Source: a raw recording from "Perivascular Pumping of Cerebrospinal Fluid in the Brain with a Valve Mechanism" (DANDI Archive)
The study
The authors image penetrating branches of the middle cerebral artery by two-photon microscopy in living mice, at two depths (0 and 100 µm), and stimulate the whiskers with air puffs to study functional hyperemia, the blood-flow response to neural activity. The study asks how arterial wall motion could pump cerebrospinal fluid along the spaces around these vessels.

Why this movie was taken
It is one of many similar recordings, collected across mice and depths to measure artery diameter before, during and after whisker stimulation; it was not chosen for what it shows and may be uneventful. Female C57BL/6JRj mouse, 87 days old; the deeper plane, 100 µm (from the session name; the file's stock description says 0 µm). One grayscale panel: FITC dye in the blood makes vessel lumens bright, so their width reports diameter. The round profile near the centre is the penetrating artery in cross-section, with other vessels around it. Baseline 0-30 s, air puffs 30-60 s, no stimulus 60-89 s (protocol timing). Each of 178 frames averages 57 raw frames (0.5 s), so heartbeat pulsation is not resolved. Contrast is fixed; motion and bleaching are uncorrected; comb-like edges are a scan artefact. Scale not recorded.

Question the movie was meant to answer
Does the lumen of the penetrating artery change in width around the whisker stimulation, and if so when, in which direction and by how much?

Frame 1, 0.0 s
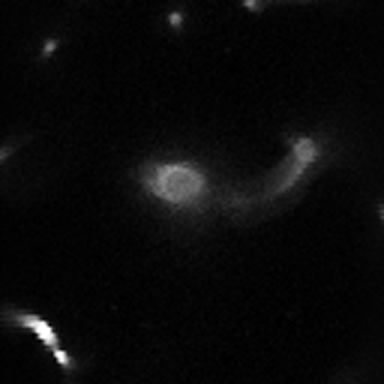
The penetrating artery carries blood from the pial surface down into the cortex, and at this depth a ring of smooth muscle around its endothelium sets its calibre. At rest this muscle holds a partial contraction. From other work, active neurons, astrocytes and interneurons release vasodilators, and capillary endothelium can send hyperpolarization upstream; muscle calcium falls, the wall relaxes, and more blood enters. Because the artery is sheathed by a perivascular space, its wall movement could also displace cerebrospinal fluid, which is what the study asks. The air puffs, due at 30 s, will drive barrel cortex and test whether this lumen widens.

Now the system is in unstimulated baseline. The artery is open and perfused: FITC-filled plasma fills a slightly oval lumen, with a brighter rim around a dimmer core, probably because red cells, which exclude the dye, travel mostly along the axis and leave a plasma-rich layer at the wall. A curved vessel fades toward the artery, so it may be a side branch leaving the focal plane, though the junction is not resolved. Small profiles farther out are probably capillaries, including the very bright segment. The wall and fluid space are unlabelled, and one frame cannot show whether resting tone is steady.

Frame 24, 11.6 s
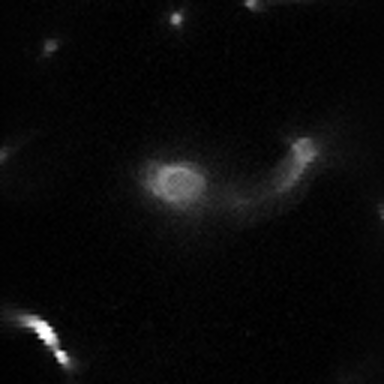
The artery is holding its resting calibre, so its smooth muscle is probably keeping a steady partial contraction, with wall tension balancing blood pressure. Over these 12 s of baseline the lumen keeps the same oval outline and nearly the same width, and the curved vessel beside it shows no clear change in calibre either. In other work, cortical arterioles at rest often show slow vasomotion near 0.1 Hz, driven by rhythmic muscle calcium and ongoing neural activity. This interval spans about one such cycle, and no large swing appears, although a change of a few percent could escape the eye.

The bright rim and dimmer core persist across the interval, which fits continuous flow with red cells concentrated toward the axis, though the individual cells are blurred out. One small, probably capillary, profile dims while another brightens slightly; passing red cells or a slight focus shift could explain this, so it is not evidence of a diameter change.

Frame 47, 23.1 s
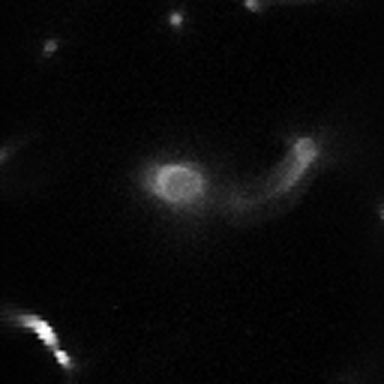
The artery is still holding its resting calibre, so its smooth muscle has probably kept much the same tone through most of the baseline. From 11.6 to 23.1 s the lumen width stays within about 3% of its mean, with one small rise near 18 s that is gone two seconds later. With about 23 s observed, roughly two cycles of a 0.1 Hz vasomotion rhythm would fit, yet no large swing is evident. This gives a fairly steady reference for the whisker response, as the puffs have not begun.

Inside the lumen, the rim now stands out more clearly around a rounder core, while the outer edge has not moved, so this is not dilation. A small focus shift or a different average of passing red cells could explain it.

Away from the artery, a thin vessel at the field's edge loses about half its dye signal for roughly a second near 13 s, while one distant capillary brightens in the same frames. The artery does not change, so a focus shift is unlikely. Dye-excluding blood cells probably filled the first vessel briefly while plasma predominated in the second; the two may belong to one capillary path, though no link is seen.

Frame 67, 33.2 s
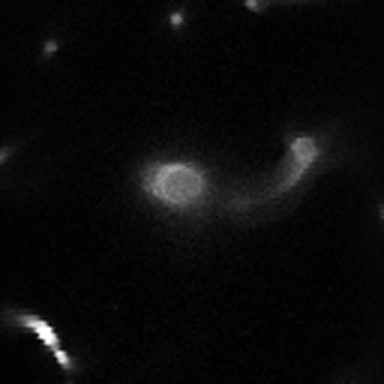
The penetrating artery is starting to dilate, about 3 s after the protocol's puff onset. Its lumen had already drifted to about 3% above the baseline mean by 29 s, before any puff, and it holds there until 32.2 s; then it widens to about 6% by 33.2 s, beyond the baseline flicker of 1-2%. Rim and outer edge move outward together, which fits real widening better than the earlier rim change did.

The round end of the curved vessel broadens by about 8% in the same frames, so its wall may be relaxing too. In other work, cortical arterioles begin to dilate within a second or so of sensory input and peak a few seconds later, as nitric oxide, prostanoids and potassium from active cells lower smooth-muscle calcium. None of these signals is seen here, and this onset is a little slow by comparison. The small drift before the puffs shows that ongoing tone changes are present, so a spontaneous wave is not yet excluded. Persistence of the wider lumen would support a whisker-driven response.

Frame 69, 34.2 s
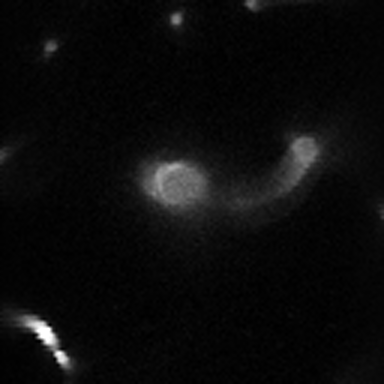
The penetrating artery keeps widening, which strengthens the case for whisker-driven dilation. About 4 s after the scheduled puff onset, its lumen is about 11% wider than at baseline, roughly doubling the gain seen at 33.2 s within one second. The outer edge moves outward all around the lumen, least on the side facing the curved vessel. That is what relaxation of the whole muscle ring would produce, and it exceeds any flicker in the first 30 s.

The curved vessel's round end is about 13% wider than at rest, so the change at 33.2 s was probably its own dilation. If it is a branch of this artery, relaxation is probably spreading between the two: in other work, hyperpolarization travels along endothelium through gap junctions and into the smooth muscle, so connected segments relax almost together. The distant capillary profiles hold position and brightness, which argues against a large sideways or axial shift. A spontaneous dilation that happens to coincide with the puffs is still possible from one trial.

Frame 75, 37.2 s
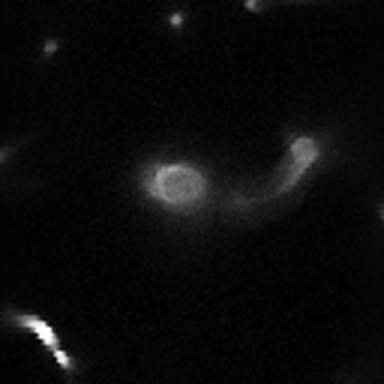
The penetrating artery is now giving back part of its dilation while the puffs are still scheduled, so its smooth muscle is probably regaining tone. The lumen stays near its widest until about 35.2 s, some 12% above baseline, then narrows, and at 37.2 s it is still about 8% wider than at rest. The curved vessel's round end peaks at about 15% in the same second and has fallen to about 11%, which fits a shared change in tone, although the link between the two is still unresolved.

In other work, sustained whisker stimulation often evokes an early dilation peak followed by a lower plateau, as cortical firing adapts and muscle calcium recovers. That could explain this partial reversal. However, a rise and fall over several seconds also resembles part of a slow vasomotion wave, so the shape alone does not prove a whisker-driven response. The distant capillaries hold position to within a few percent of the artery's width and keep their brightness, so a focus shift is unlikely to explain changes this large in two vessels.

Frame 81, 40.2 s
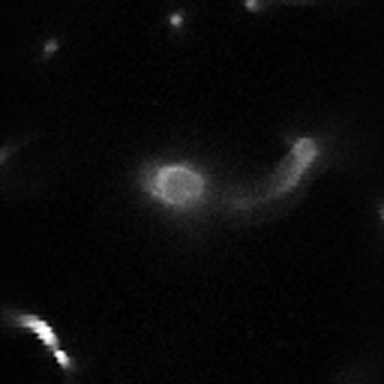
The penetrating artery goes on narrowing, so its smooth muscle is still regaining tone about 10 s after the scheduled puff onset. Its lumen falls from about 8% above baseline at 37.2 s to about 5% by 40.2 s, more slowly than it opened: the rise took about 2 s, while this return has already lasted 5 s. Relaxation faster than recovery is typical of a vessel whose muscle calcium is lowered quickly and then restored gradually.

The curved vessel's round end gives back about half of what remained, from roughly 11% to 5% above rest, so the two vessels still change tone together. The artery remains slightly wider than at rest. A lower plateau, in which weaker, adapted vasodilator drive balances returning muscle tone, would fit if this remainder persists; a vasomotion wave still on its way down would also look like this, and 3 s is too short to separate the two.

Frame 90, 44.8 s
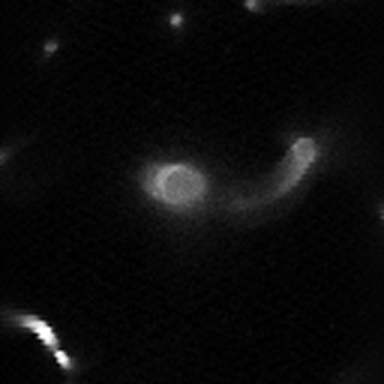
The penetrating artery begins a second dilation about 14 s after the scheduled puff onset, so its smooth muscle is relaxing again. From 40.7 to 44.3 s the lumen holds about 3-6% above baseline, then it jumps to about 9% by 44.8 s, within a single half-second. The lower plateau therefore lasted only about 4 s. The rim brightens into a crescent on the side away from the curved vessel as the lumen grows.

The curved vessel's round end had returned to its resting width by 40.7 s, and it too broadens to about 10% above rest by 44.8 s. Two vessels widening together again fits shared relaxation. The distant capillaries hold their brightness, so a focus shift is a weak explanation.

The onset falls about 11 s after the first, close to the period of 0.1 Hz vasomotion. It could be the next crest of such a rhythm, a new burst of whisking or body movement, or a second phase of the response to continued puffs; nothing here reports neural activity or behaviour, so these remain guesses.

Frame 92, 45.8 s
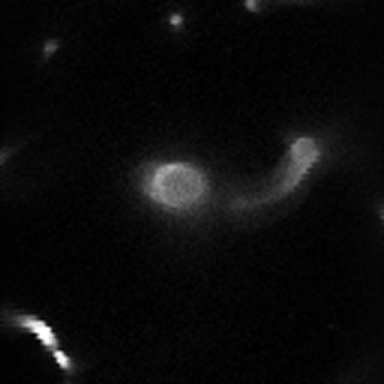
The penetrating artery is dilating fast, so its smooth-muscle ring is relaxing strongly for the second time. Within this one second the lumen goes from about 9% to about 15% above its baseline width, already wider than at the first peak near 35 s. Compared with rest, the outer edge lies farther out all around the lumen, which is what relaxation of the whole ring should give. It has moved least toward the curved vessel and on the upstroke side nearest the crescent, partly because the tissue has also shifted slightly, by less than 3% of the lumen's width. The dim core grows with the lumen.

The curved vessel's round end broadens from about 10% to 16% above rest, so both vessels again share the change. The distant capillaries keep their size and brightness overall, which makes refocusing an unlikely cause.

In awake mice, 30 s of whisker stimulation can produce an early dilation peak and then a larger late phase that depends partly on astrocyte calcium (PMC9780254). A late phase would fit the size, but this rise is abrupt, more like a new wave than a slow build-up.

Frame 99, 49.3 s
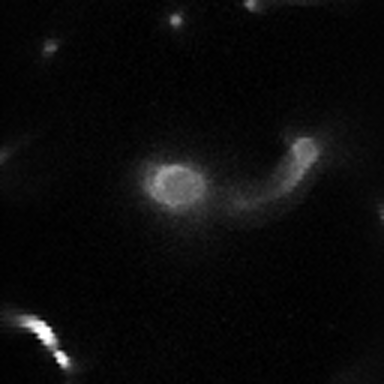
The penetrating artery has passed the crest of its second dilation and is beginning to narrow, so its smooth muscle is regaining tone. The lumen holds about 14-15% above baseline until 46.8 s, the widest so far, and then declines to about 11% by 49.3 s, some 19 s after the scheduled puff onset. The short axis, which gained most, also gives back most.

The curved vessel's round end reaches about 18% above rest near 48 s, slightly after the artery's crest, and is down to about 13% at 49.3 s. This close pairing supports tone changes shared along connected vessels, although the junction itself is unresolved.

The second wave is larger and stays near its crest longer than the first. That does not fit an early peak followed by a steady plateau. In other work, long whisker stimulation can give a larger late phase (PMC9780254), and fidgeting or whisking also drives large dilations in head-fixed mice (PMC8802326). With behaviour unrecorded here, either is possible, as is vasomotion enlarged by the stimulus.

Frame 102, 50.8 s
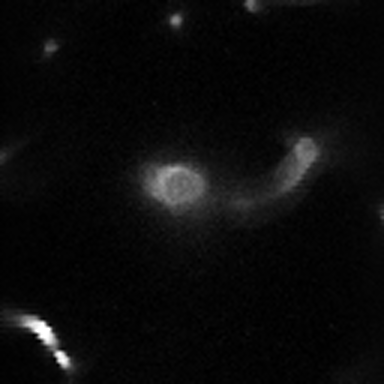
The penetrating artery keeps narrowing, so its smooth muscle goes on regaining tone while the puffs are still scheduled. In these 1.5 s the lumen falls from about 11% to about 8% above baseline, drawing in mainly on the side where it had bulged out most, and the rim closes around a smaller core.

The curved vessel's round end returns faster, from about 13% to about 4% above rest. In other work, smaller arterial branches can show larger and faster changes in tone than the parent vessel, which may apply if this is a branch. The distant capillaries hold position and brightness, so the paired narrowing is unlikely to be a shift in focus.

As after the first wave, recovery is slower than the opening had been: the rise took about 1.5 s, and the decline has now lasted 4 s.

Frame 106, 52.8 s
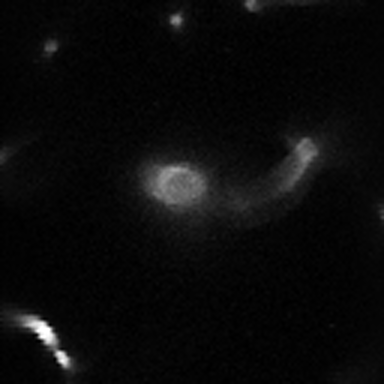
The penetrating artery continues its recovery about 23 s after the scheduled puff onset, so its smooth muscle is still regaining tone under continued stimulation. The lumen is now about 5% wider than at baseline, down from about 8% at 50.8 s, with small flicker on the way. This is roughly where it paused between the two waves.

The curved vessel's round end has gone further: it is about 6% narrower than at rest. A dip below resting width after dilation may reflect muscle tone overshooting as it recovers, or reduced filling as the wave passes. The stretch nearest the artery also becomes more diffuse, so a slight change of level may contribute to that vessel's appearance. The two vessels therefore share the direction of change, but the curved one returns sooner and farther, and its width is not simply a copy of the artery's.

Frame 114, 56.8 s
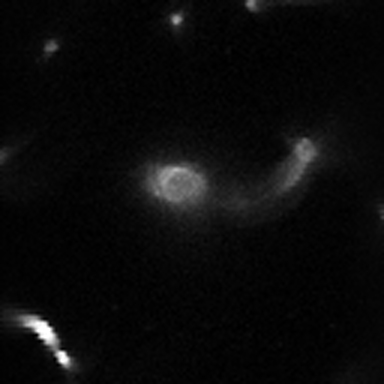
The penetrating artery returns to its baseline calibre by about 56 s, while the puffs are still scheduled, so its smooth muscle has regained its resting tone. The lumen falls from about 5% above baseline at 52.8 s to within 1% at 56.3 s. The second dilation has thus lasted about 11 s from onset to full recovery.

The curved vessel's round end stays some 4-7% narrower than at rest for most of this interval, so its muscle may be holding slightly more tone than at the start. The bright crescent inside the artery fades as the lumen closes.

Full recovery under continued puffs means that vasodilator drive does not hold the artery open to the end of the stimulus. Cortical firing may have adapted, or the second wave may not have been driven by the puffs directly. With the lumen already at rest, little narrowing can be expected from recovery alone when the puffs end at 60 s.

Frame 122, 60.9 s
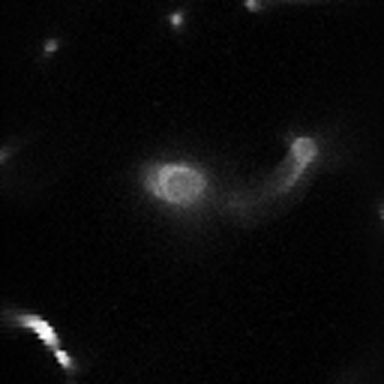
The penetrating artery dips about 2% below baseline near 57.5 s and then widens slightly, to about 3% above baseline at 60.9 s, one second after the scheduled end of the puffs. The change is small beside the two dilations during the puffs and only a little larger than the flicker. Both axes of the lumen grow, so slight relaxation of the muscle ring is plausible.

The curved vessel shows the swing more clearly: its round end goes from about 10% narrower than at rest to about 7-10% wider between 57.5 and 60 s, then begins to slim. The distant capillaries change little in these seconds, so this is probably a real third, weaker relaxation, strongest in that vessel. It follows the second onset by about 14 s, which fits an irregular slow wave. A response to movement around the end of the puffs is another possibility, but it starts before the scheduled end and so is not an off-response.

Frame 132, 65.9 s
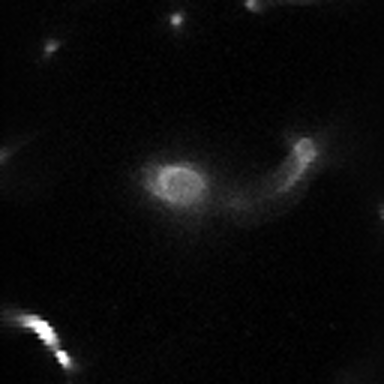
The penetrating artery is close to its baseline calibre about 6 s after the scheduled end of the puffs, so its smooth muscle is holding near-resting tone. The lumen settles from about 3% to about 1% above baseline, within the usual flicker, and both short-axis edges move slightly the same way, which points to a small tissue displacement.

The curved vessel's round end slims from about 5% wider than at rest to about its resting width, ending its brief broadening around 60 s. That vessel had changed more than the artery throughout the swing, so a difference in size between the two is no argument against a change in tone.

The very bright capillary brightens further, through refocusing or fewer red cells. Because the artery had already returned to baseline before the puffs ended, the lack of a clear narrowing now is expected and says little about how stimulation controls it.

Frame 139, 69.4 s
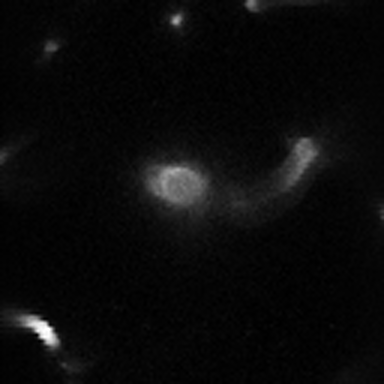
The striking event is in the very bright capillary, where dyed plasma is almost completely lost from the gap and the shorter stretch beyond it between 68.9 and 69.4 s. This stretch was bright until the preceding frame, which dims only slightly, while the longer stretch stays bright except at its tip. A dye-excluding body, about half as long as the artery is wide at rest, has probably arrived and filled the lumen there. A leukocyte or a compact cluster of red cells would do this. In other work, cortical capillaries stall briefly, often for less than 8 s (PMC10495839), and leukocyte plugging is one cause (PMC8962364). A focus shift is unlikely, because the other vessels hold their brightness. The older gap had stayed in one place for 69 s, so it is probably a bend or narrowing, which would be a likely place for a stiff cell to lodge.

The penetrating artery is about 2% narrower than at baseline about 9 s after the scheduled end of the puffs, a few points below its width at 65.9 s. That is near the flicker, so slight tightening is possible but not established.

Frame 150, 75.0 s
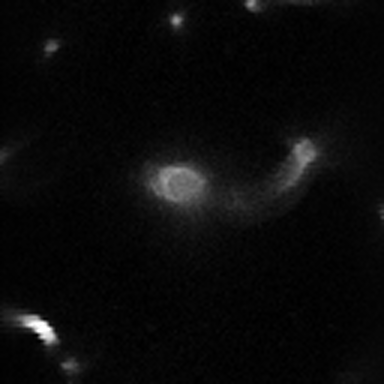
The penetrating artery has regained tone and is now slightly tighter than before the puffs, about 15 s after their scheduled end. Its lumen has been about 4-6% below the baseline width since 72 s, and the curved vessel's round end is about 5-8% narrower. The step is small but lasts for several seconds in both vessels. Because the artery's plasma also brightens a little, a threshold held fixed gives only about 2%, so the amount is uncertain.

In the very bright capillary, the dark body persists and creeps toward the longer stretch. It keeps the same length, and both its ends advance together, by about a fifth of that length since 69.4 s. Faint plasma signal fills in behind it at the far end of the shorter stretch, while the tip of the longer stretch darkens ahead of it. Movement as one unit of constant length fits a single lodged cell, probably a leukocyte squeezing through, better than a stream of separate red cells or a shift in focus. If flow is pushing it, blood in this capillary runs from the shorter stretch toward the longer one.

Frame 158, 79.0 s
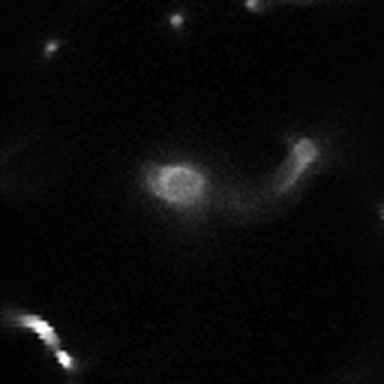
The dark body leaves the capillary's lodging site between 78.5 and 79.0 s, and plasma dye returns at once. Until then it kept its length and crept on toward the longer stretch, speeding up slightly, so that since 69.4 s it has moved by about half its own length; plasma signal grew steadily behind it. By 79.0 s the shorter stretch is at least as bright as before 69 s, the gap is back in its old place, and only the longer stretch's tip is still dim. A slow squeeze followed by sudden release fits a leukocyte freed after about 10 s. Its nature is a guess, since nothing labels it, but the movement toward the longer stretch is seen.

A second interruption begins at 76.5 s: the thin vessel at the field's edge, level with the artery, loses most of its signal within one frame, while a distant capillary brightens. Both stay changed through 79.0 s as the artery holds its appearance, so altered red-cell and plasma content is likelier than refocusing.

The penetrating artery regains about 2% and remains about 2% below its baseline width, so its muscle tone is near or just above resting.

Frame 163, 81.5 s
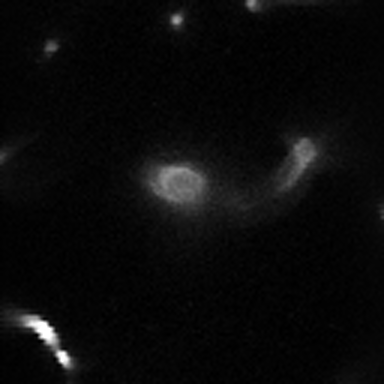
The edge vessel level with the artery regains its dye between 79.5 and 80.5 s, about 4 s after losing it, and the distant capillary that had brightened dims back to its usual level by 81.5 s. Opposite, nearly simultaneous changes in two small vessels suggest that they share a flow path: when dye-excluding cells occupy one, plasma-rich blood predominates in the other, and both reset when the cells move on. The connection is a guess, because it is not in the plane. The artery and other capillaries do not change with them, so a focus shift is a poor explanation.

The penetrating artery stays about 3% below its baseline width about 21 s after the scheduled end of the puffs, with no trend in this interval, so its smooth muscle is probably holding slightly more tone than before stimulation.

In the very bright capillary, plasma signal refills the tip of the longer stretch, completing recovery after the body's release.

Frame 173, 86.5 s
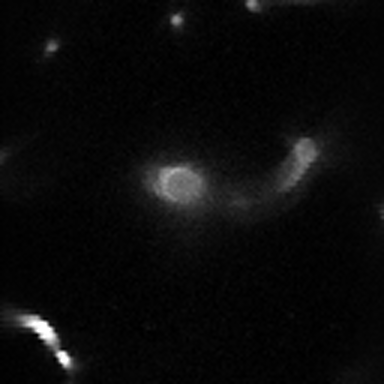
The penetrating artery remains slightly tighter than before the puffs, about 26 s after their scheduled end. Its lumen is about 3-5% below the baseline width through these 5 s, so its smooth muscle is probably holding a little extra tone, with no new dilation. Part of this may be the brighter plasma rather than a narrower wall. The curved vessel's round end fills back to its resting width, so it does not share the artery's remaining tightness at this moment.

The edge vessel begins to lose its dye signal again at 86.5 s, and the same distant capillary brightens in the same frame, repeating the earlier pairing. Because it recurs while the artery and most other vessels hold steady, blood cells are probably redistributing along a path that links the two small vessels.

In the very bright capillary, plasma again fills both stretches and the gap stays where it was before the stall, which supports a fixed bend or narrowing there. Flow has probably resumed fully.

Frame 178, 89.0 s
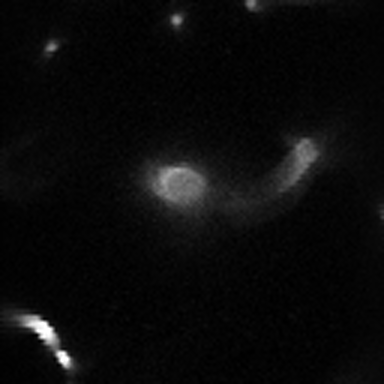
The penetrating artery ends the recording open and about 3-5% below its baseline width, about 29 s after the scheduled end of the puffs, so its smooth muscle is probably holding slightly more tone than at the start. The curved vessel's round end is near its resting width.

The edge vessel on the far side of the artery has lost most of its dye signal by 87.0 s and stays dark to the end, while the distant capillary stays brighter. This second sustained episode, following the one at 76.5-80.5 s, again points to blood cells held in one small vessel with plasma-rich blood in the other. The very bright capillary keeps plasma on both sides of its gap, so its stall ended with release.

Overall, the artery dilated twice during the puffs: to about 12% near 35 s and to about 15% near 46 s, returning to baseline by 56 s. The curved vessel followed both. The first wave fits functional hyperemia in timing and direction; the second may be a further phase, vasomotion or movement. No plateau lasted to the end of the puffs, and no clear off-response followed.

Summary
The penetrating artery feeds the cortex, and its smooth-muscle ring sets lumen width; in other work, whisker-driven neural activity relaxes this muscle within seconds. Through baseline the artery kept a steady calibre, with flicker of 1-2% and a drift to about 3% just before the puffs. During the puffs it dilated twice. It first widened from about 32.7 s to 12% above baseline at 35.2 s, fell to 3-6% by 41-44 s, then widened abruptly from 44.3 s to about 15% at 46-47 s. It was back at baseline by about 56 s, before the puffs ended. The neighbouring curved vessel widened with both waves, by about 15% and 18%. After 72 s the artery sat slightly below baseline. Separately, a dye-excluding body blocked a very bright capillary from 69.4 to 78.5 s, crept along it at constant length and was suddenly released. A vessel at the field's edge lost its dye near 13 s, from 76.5 to 80 s and from 86.5 s to the end, each time as a distant capillary brightened.

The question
Yes. The lumen widened twice within the puff period, by about 12% (peak 35.2 s) and about 15% (peak 46-47 s), and returned to baseline by about 56 s. The edge moved outward on all sides at both peaks, while distant capillaries shifted by less than 3% of the lumen's width and kept their brightness, so motion or refocusing does not explain it. After the puffs the artery narrowed to about 3-5% below baseline from 72 s (about 1-2% with a fixed brightness threshold). The first rise began about 3 s after nominal puff onset. Two other recordings from this mouse (one at this depth, one at the surface) and one from another mouse also widened near 33-36 s, with no comparable wave in the 30 s before the puffs, which supports a whisker response. Their later waves came at different times (about 42-63 s), so the second dilation is less clearly tied to the puffs. Vasomotion, movement or a late response phase remain possible; no lasting plateau or off-response is established.

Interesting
1. The second dilation exceeded the first. In awake mice, 30 s of whisker stimulation can give an early peak and a larger late phase that depends partly on astrocyte calcium (PMC9780254), but this wave rose within about 1.5 s and faded before the puffs ended. Body movement also drives dilation (PMC8802326). The event is certain and its cause is not; whisker and body video with trial averaging would separate these.

2. The body in the bright capillary was about half as long as the artery is wide, advanced by about half its own length in 9 s, and then left within half a second. A leukocyte squeezing past the fixed gap is the likeliest cause, since leukocyte plugging is known to stall capillaries (PMC8962364). I hold this moderately; a red-cell cluster could look alike. Labelled leukocytes and fast line scans would test it.

3. The curved vessel followed both arterial waves but returned sooner and dipped below its resting width. If it is a branch, relaxation may be conducted through endothelial gap junctions. The pairing is clear, but the junction is unresolved. A z-stack would establish connection; smooth-muscle calcium imaging in both vessels would test shared relaxation.

